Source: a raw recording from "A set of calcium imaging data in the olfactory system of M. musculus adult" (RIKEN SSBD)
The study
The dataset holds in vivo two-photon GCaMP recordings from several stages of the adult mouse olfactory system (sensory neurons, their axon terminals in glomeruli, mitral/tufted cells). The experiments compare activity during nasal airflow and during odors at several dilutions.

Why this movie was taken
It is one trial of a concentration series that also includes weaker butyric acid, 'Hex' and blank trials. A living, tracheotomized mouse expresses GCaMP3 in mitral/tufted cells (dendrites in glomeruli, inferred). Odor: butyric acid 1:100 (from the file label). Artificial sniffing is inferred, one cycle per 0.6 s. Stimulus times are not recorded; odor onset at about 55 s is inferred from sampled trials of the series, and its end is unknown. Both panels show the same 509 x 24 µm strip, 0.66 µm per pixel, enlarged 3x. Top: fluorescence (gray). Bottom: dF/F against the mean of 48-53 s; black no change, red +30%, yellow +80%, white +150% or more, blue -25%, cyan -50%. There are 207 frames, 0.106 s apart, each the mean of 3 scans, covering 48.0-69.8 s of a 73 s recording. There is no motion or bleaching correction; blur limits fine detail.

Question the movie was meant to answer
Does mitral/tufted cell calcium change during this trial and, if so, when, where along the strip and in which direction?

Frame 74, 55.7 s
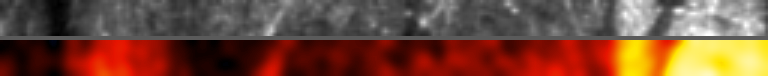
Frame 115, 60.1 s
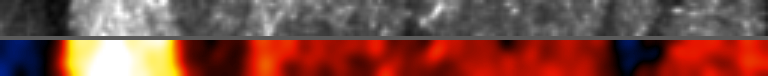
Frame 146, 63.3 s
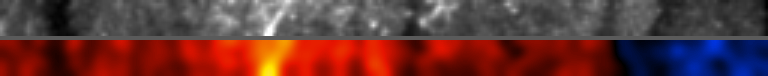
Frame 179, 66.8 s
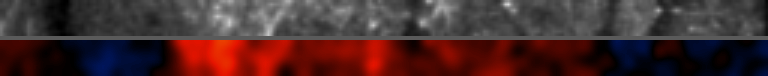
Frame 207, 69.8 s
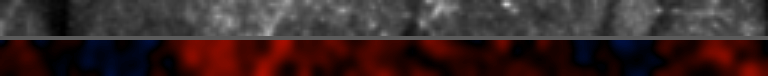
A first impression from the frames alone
A silent flank beside the strongest responder becomes active only as that responder collapses. Seen: from 56.7 to 61.0 s this flank stays near baseline, although the broad-gap tufts on one side are up by about 100% or more and the branching process on the other side is moderately raised. It rises from about 61.7-62.3 s, becomes clearly bordered by 64.2 s and looks strongest near 66.0 s. That is later than the branching process (about 63.0 s), and it is still raised at 66.8-68.5 s. Its edge lies where the former responder ended, so the active and quiet sides swap. The notes group it with the branching process, but its time course differs. Inference: lateral inhibition from the responder may hold these dendrites down and release them at odor offset. Slow independent recruitment, or a separate glomerulus with its own offset response, would also fit. Silence alone does not prove inhibition, because the flank did not fall clearly below baseline during odor.

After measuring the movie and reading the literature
A quiet neighbor brightens when the odor ends
In a mouse's olfactory bulb, a narrow patch beside the strongest butyric-acid responder stayed near baseline during the odor and brightened around its likely end in 2 of 3 butyric-acid trials; one trial with another odor suggests that it is a separate patch, but what held it back or switched it on was not tested.

What decides the mechanism could not be tested: no trial silences the strong responder, blocks inhibition or varies odor duration. The first reader's idea, release from that neighbor's inhibition, is therefore neither supported nor refuted.

What is seen is a narrow strip of neuropil at +14% while the responder beside it is at +270% (57-61 s). It climbs to +67% at 62-63.5 s and remains at +44% at 66.5-68 s. Its step across 61 s, 0.53, exceeds the largest comparable fluctuation, 0.22, and every part of the strip shares it. Among 3 butyric trials the late rise is clear in 1 (1:100), marginal in 1 (1:300, step 0.24) and undetected in 1 (1:8100). It is absent in the one blank. All are single trials from one mouse. The flank peaks near 63 s with the branching process, not at 66 s. Its order relative to the responder's fall changes with the criterion.

In the one Hex trial the flank responds strongly, then alone stays bright over about 39 um when its neighbors are back at baseline. It is most likely a separate glomerulus (inference). The swap of active and quiet sides is then a border between two glomeruli.

An OFF response of this glomerulus to strong butyric acid is the simplest reading, about 60%. The branching process and the neuropil beyond it, though active during odor, step up with it in both strong doses; a region farther right does not. At 1:8100 the flank is as low or lower during odor while the responder is silent, so a quiet flank does not require that neighbor. Measurements against this reading: the responder's regression weight on the flank is negative in both trials where the flank rises late, at lags 0 and 0.4 s, though it weakens at 0.8 s and turns positive at 1:8100. The branching process's brief bump at 1:8100 does not survive a window test, so I no longer use it as evidence of independence. Release from the neighbor keeps about 15%.

Could processing have made it? The 3-scan averaging and blur cannot delay a signal by seconds, and the gray panel, which is not baseline-divided, shows the rise. Gamma and the unsubtracted offset affect sizes, so percentages are approximate. The excerpt ends at 69.8 s, before the flank has returned to baseline, and one thin optical plane cannot exclude axial movement, although texture is unchanged.

Glomerular OFF responses of mitral/tufted cells are known (PMC13066794); OFF glomerular regions were counted earlier (PMC3578271). What remains is one local example. The source paper could not be opened.

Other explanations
1. Release from inhibition by B (first reader), about 15%. For: B's weight in a B + D or B + E regression of C is negative with a bootstrap interval excluding zero at lags 0 and 0.4 s in 2 of 2 trials where C rises late; at lag 0.8 s it still excludes zero in 1:300 but not in 1:100. B's fall overlaps C's rise in both. Against: C is not clearly below baseline in either (+14%, +7%); C sits lower at 1:8100 (-5%), where B is silent during odor; in Hex B and C are both strongly active, and B's weight there changes sign with lag; at 1:8100 it is positive. Tests that would decide it (B silenced, GABA block, varied duration, B active without butyric acid or Hex) cannot be run here.
2. Diffuse or within-glomerulus inhibition ending with the odor: a circuit form of the best explanation, inside its 60%.
3. Leftover Hex reaching this Hex-sensitive patch, about 10%. The blank and 1:8100 lack the rise, but contamination of the strong butyric vials is not excluded.
4. Light spread from B or D, about 5%: C is quiet when B is brightest, and C/D changes almost fourfold.
5. Focus, motion, baseline fluctuation or display processing, about 5% in 1:100; more in 1:300.
About 5% is left for causes not listed.

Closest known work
Nearest: PMC13066794 (passages opened): two-photon imaging of mitral/tufted dendrites by glomerulus in awake mice; largely different glomeruli active during and after odor; the authors suggest, without testing, release of odor-evoked inhibition. Same: glomerular M/T OFF responses. Differs: other odors, one concentration, awake. Left as new here: only one example at two butyric doses beside a strong responder.
PMC3578271 (passages opened): OFF responses in juxtaglomerular neurons checked by varying duration; 2% of 91 responding glomerular regions OFF.
PMC8059884 (passages opened): diverse glomerulus-specific input dynamics and little evidence for lateral suppression of M/T cells.
PMC6397952 (passages opened): M/T spiking to concentration decrements.
PMC7335155 (passages opened): receptor antagonism in mixtures; no offset rebound in the passages read.

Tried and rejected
Scaled copy of D: rejected by the C/D ratio. Spill from B: B alone explains none of C (R2 0.00). Edge effect: all four sub-bins rise. Field-wide step: F does not step, G barely falls, H falls. Motion and saturation: a check. Focal change: texture constant; axial motion not fully excluded. Sniff phase did not discriminate. Withdrawn on rechecking: that D's late step at 1:8100 shows independence from B (fails the window test), and that C clearly starts before B falls (criterion-dependent). First registration attempt failed on a software argument, repeated in a check.

